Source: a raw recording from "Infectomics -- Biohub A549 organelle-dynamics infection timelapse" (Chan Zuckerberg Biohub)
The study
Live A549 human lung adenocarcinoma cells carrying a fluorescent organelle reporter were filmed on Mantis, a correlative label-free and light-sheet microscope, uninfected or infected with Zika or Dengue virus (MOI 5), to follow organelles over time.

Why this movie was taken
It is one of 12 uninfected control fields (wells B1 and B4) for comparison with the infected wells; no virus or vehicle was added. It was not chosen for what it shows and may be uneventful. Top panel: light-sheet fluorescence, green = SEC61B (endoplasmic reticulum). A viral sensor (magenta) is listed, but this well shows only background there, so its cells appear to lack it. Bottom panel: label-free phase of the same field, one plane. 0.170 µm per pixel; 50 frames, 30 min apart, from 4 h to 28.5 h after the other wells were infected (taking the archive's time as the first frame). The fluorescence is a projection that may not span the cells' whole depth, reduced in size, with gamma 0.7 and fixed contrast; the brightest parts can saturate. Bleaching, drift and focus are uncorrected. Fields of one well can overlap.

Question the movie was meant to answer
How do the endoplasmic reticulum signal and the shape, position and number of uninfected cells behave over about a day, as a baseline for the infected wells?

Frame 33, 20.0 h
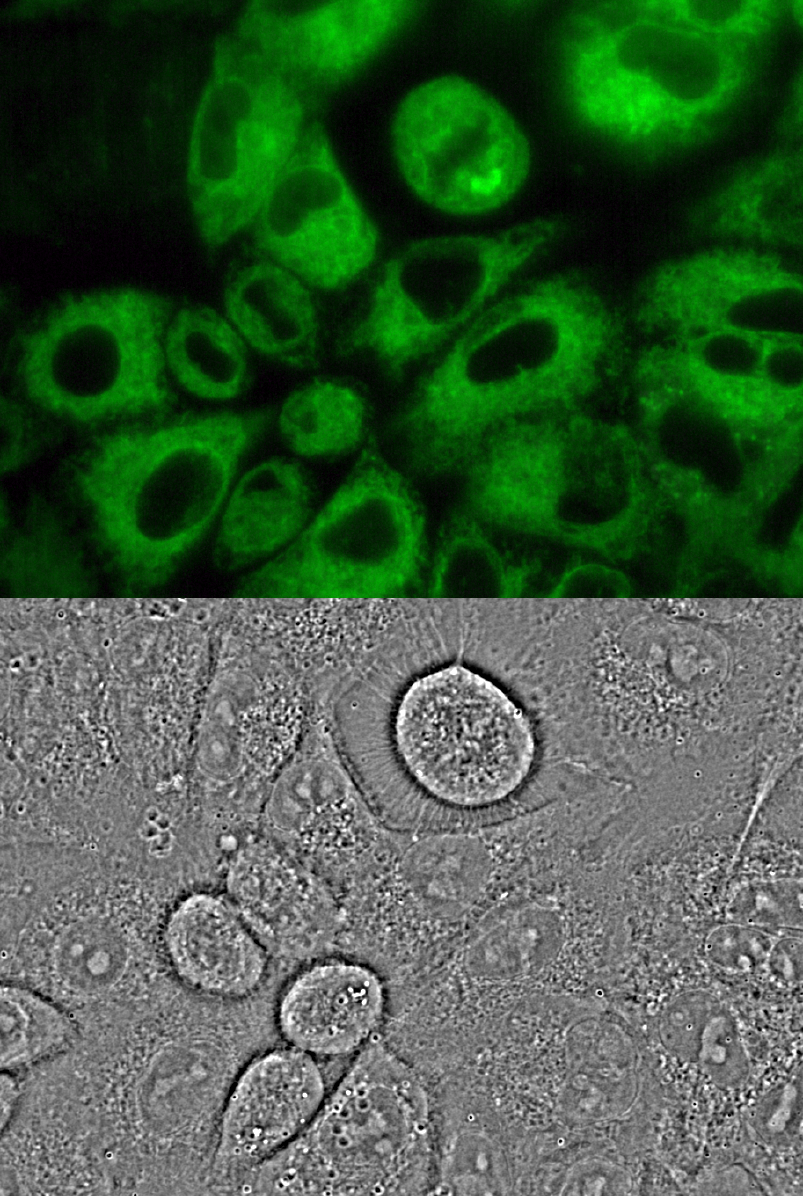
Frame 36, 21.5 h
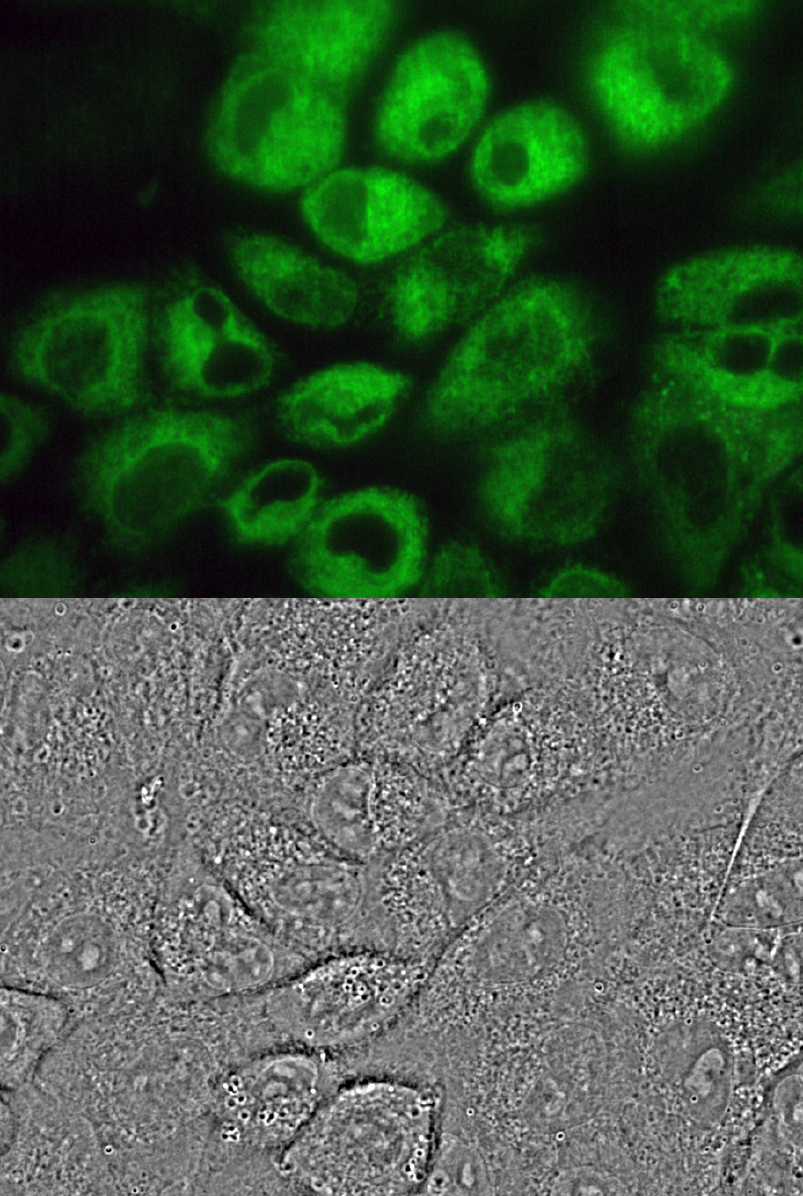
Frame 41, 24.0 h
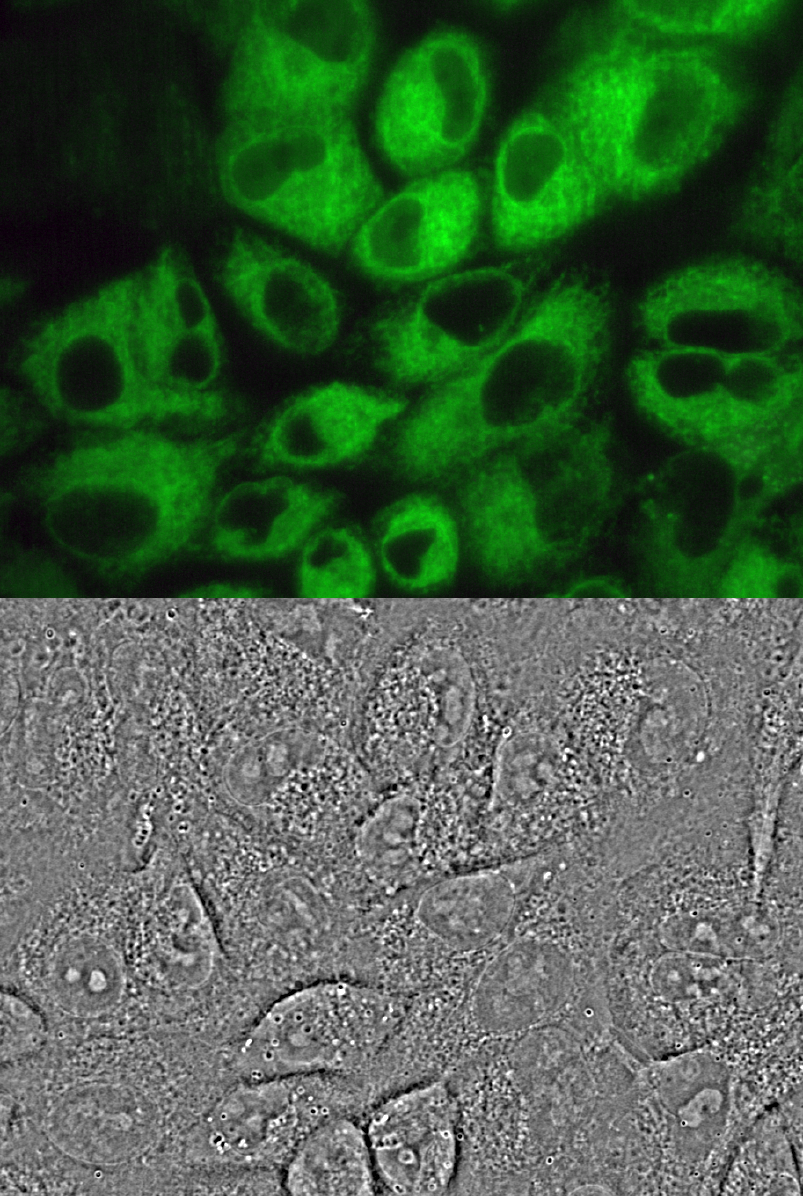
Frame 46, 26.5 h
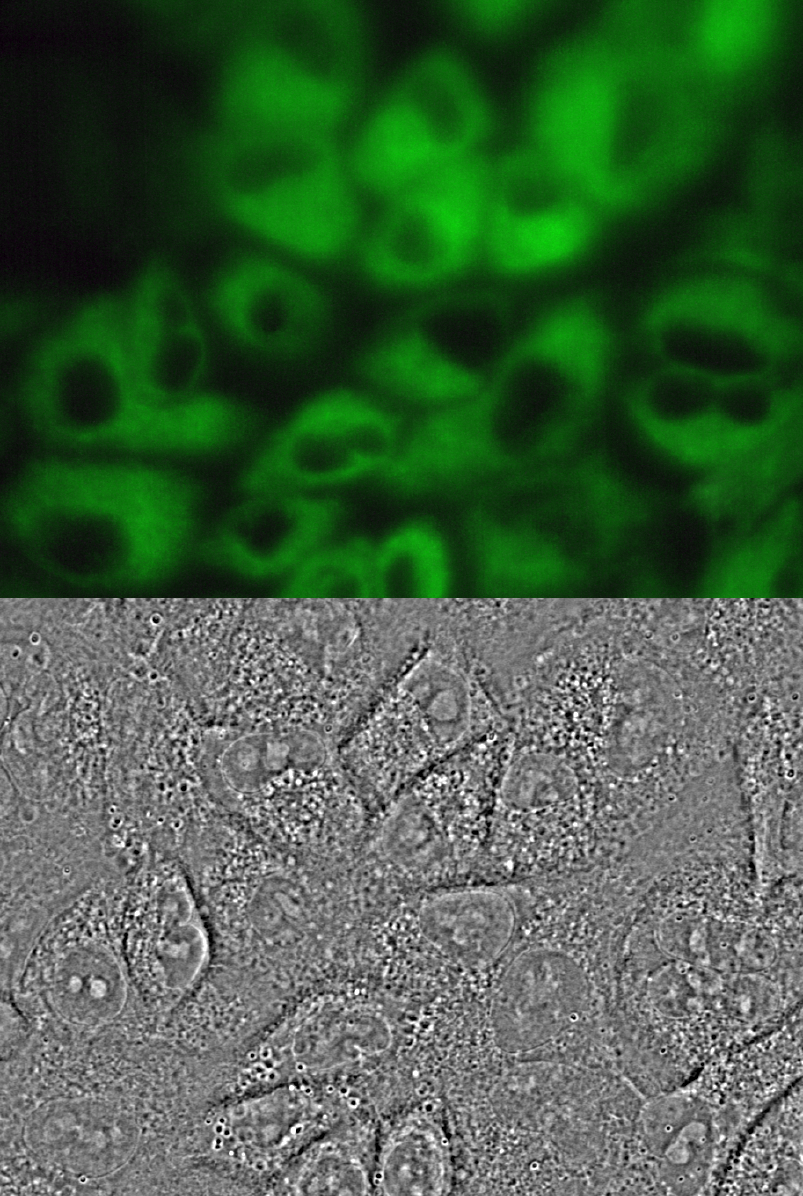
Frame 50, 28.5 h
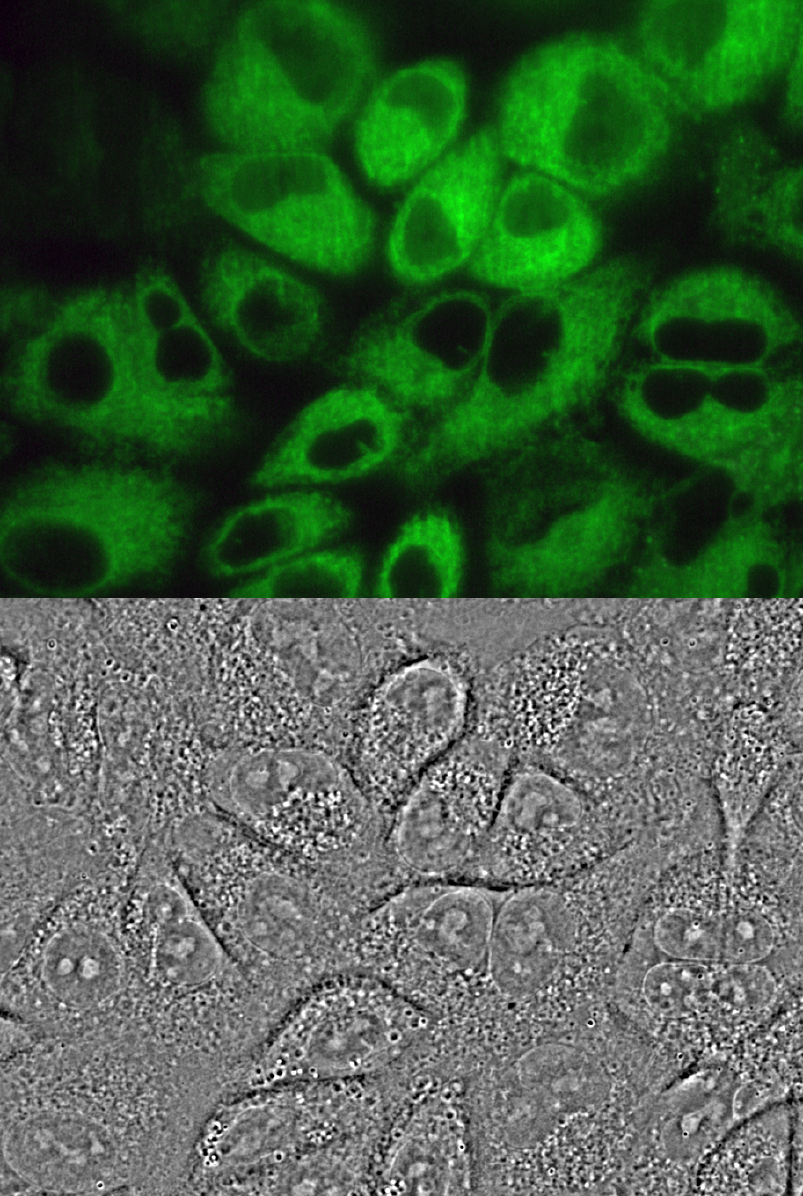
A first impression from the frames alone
One daughter keeps a two-compartment nucleus for about 8 h while its sister has a single nucleus. Other daughters also begin with divided or slit-like nuclear spaces (9.0-9.5 h, 16.5 h), but these become one oval within about 0.5-1.5 h. This daughter keeps two ER-rimmed compartments from 20.5 to 28.5 h, apparently joined by a neck at 25.5 and 27.5 h and pinched apart again at 26.0 and 28.5 h. Its sister has a single nucleus, so the defect is not shared. Inference: a deeply constricted nucleus, perhaps from a lagging chromosome mass or ER trapped between chromatin lobes at mitotic exit, is likelier than two separate nuclei. Changing sampled height could produce the apparent joining.

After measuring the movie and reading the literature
Newborn cell keeps a pinched nucleus for hours
After one uninfected lung cancer cell divided, one daughter showed a nucleus in a large and a small lobe for about eight hours while its sister's looked like a single oval, and six of sixteen other newborn cells inspected by eye in the same well also stayed lobed for four hours or more.

What could not be tested comes first: no DNA or lamin marker and no full-depth stack is available, so whether the two lobes are one nucleus, and what made them, cannot be settled.

At mitotic exit the nuclear envelope is rebuilt from ER around each chromosome set, normally giving one smooth nucleus. Here the mother rounds at 19.5 h and has divided by 20.0 h. Its left daughter shows a large and a small ER-rimmed compartment in 13 of 17 frames from 20.5 to 28.5 h, median area ratio 0.42. Phase shows rims and nucleolus-like bodies in both, including in three frames when the fluorescence loses the small one. That much is seen, in one cell.

I infer one deeply constricted nucleus, about 70%. At 20.0 h there was a single notched space. The ER barrier, scored from 0 (nuclear interior) to 1 (nearby ER), was 0.29-0.61 up to 25.0 h and 0.06-0.21 in five later frames; the sister scored about 0 and two neighbouring nuclei in another cell 0.85-1.02. Against this, 27.0 h scores 0.64-0.73, another method gives 0.28-0.30 in two late frames, and the controls are few. A separate large micronucleus stays possible at about 20%.

Projection matters. ER above or below a neck can fill it in and make one nucleus look divided, and changing height can hide a lobe; this could produce the apparent re-joining and re-pinching. It does not readily explain both lobes in single-plane phase. Gamma was inverted before scoring, but the black point was not recovered.

The first reader's contrast fails. By eye and not blind, 7 of 19 enlarged daughters stayed lobed for 4 h or more: 3 of 8 here, 3 of 6 and 1 of 3 in two other fields of this well, 0 of 2 in a Zika field. Crops were partly chosen for lobes, so this is not a rate. One repeat scored 0.45-0.72 throughout and may be truly separated. Conversely, several lobes in one division largely coalesced within about 2.5 h, so persistence is not universal.

The notch faces an ER-rich mass, but lagging chromosomes, trapped ER and centrosome-side indentation are untested. The nearest paper opened, PMC4350100, reports lobulated nuclei at mitotic exit after YB-1 loss and notes them in cancer cells; TPX2 and LAP1 excess also misshape nuclei. What remains is a few time courses in one uninfected well. The record is silent on nuclear shape. The use is a caution: lobed nuclei do not require virus, and a viral effect would need matched counts.

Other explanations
(a) Main nucleus plus a separate large micronucleus: about 20%. For: two rimmed compartments, septum 0.29-0.61 early and 0.64-0.73 at 27.0 h; the similar daughter in field_B_1_000001 at 0.45-0.72. Against: one notched space at 20.0 h, low septum in 5 of 6 late frames, nucleolus-like bodies in both lobes, small lobe about 0.4 of the large by area.
(b) A smooth bent or folded nucleus cut at one height: about 6% as the whole explanation. For: the small lobe fades with focus. Against: phase, an independent channel, shows both lobes in those frames. It plausibly accounts for the apparent join/pinch changes.
(c) Toroidal nucleus: about 3%. For: ER mass in the notch. Against: no closed ring in any frame.
(d) Two overlapping cells or a vacuole: about 1%. Against: followed from the mother, one cell outline, nucleolus-like bodies in both lobes.
Separate and untestable here: an effect of the SEC61B reporter, since all cells carry it.

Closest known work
NEAREST OPENED: PMC4350100 (passages read). HeLa; YB-1 knockdown gives lobulated nuclei at G1 in about 20% of cells through faulty envelope reassembly with misplaced microtubules. It says lobulated nuclei are hardly seen except in aged cells and mobile types such as myeloid and cancer cells, and cites low paclitaxel doing the same. Same: lobes arising at mitotic exit, and known in cancer cells. Differs: knockdown and HeLa. Left as new: only time courses of individual lobed daughters in uninfected SEC61B A549 cells.
PMC7072206 (passages read): TPX2 excess in RPE-1 gives doughnut nuclei from telophase, often with centrosomes inside. Same: misshapen nucleus made at mitotic exit. Differs: ring shape, overexpression.
PMC7773337 (passages read): LAP1 excess prevents membrane removal from mitotic chromatin and alters post-mitotic nuclear shape. Differs: overexpression.
PMC7502055 (search abstract only): micronuclei persist in etoposide-treated HeLa; relevant to rival (a).
PMC10822581 (search abstract only): toroidal nuclei as a chromosomal-instability marker.

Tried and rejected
Watershed areas leaked into extracellular dark and were discarded; ray casting replaced them. A check's septum values are kept because some go against my reading. Overlapping cells: rejected on outline and lineage. Duplicate adjacent frames: none. 'Unique to one daughter': rejected. Join/pinch cycle: not established. Steady neck opening: weakened by frame 47. Virus being required: rejected, since the repeats are in uninfected cells; whether virus changes frequency was not tested (2 daughters in one Zika field). No blind or complete census was made. A final search for spontaneous lobed nuclei in A549 could not run (quota).

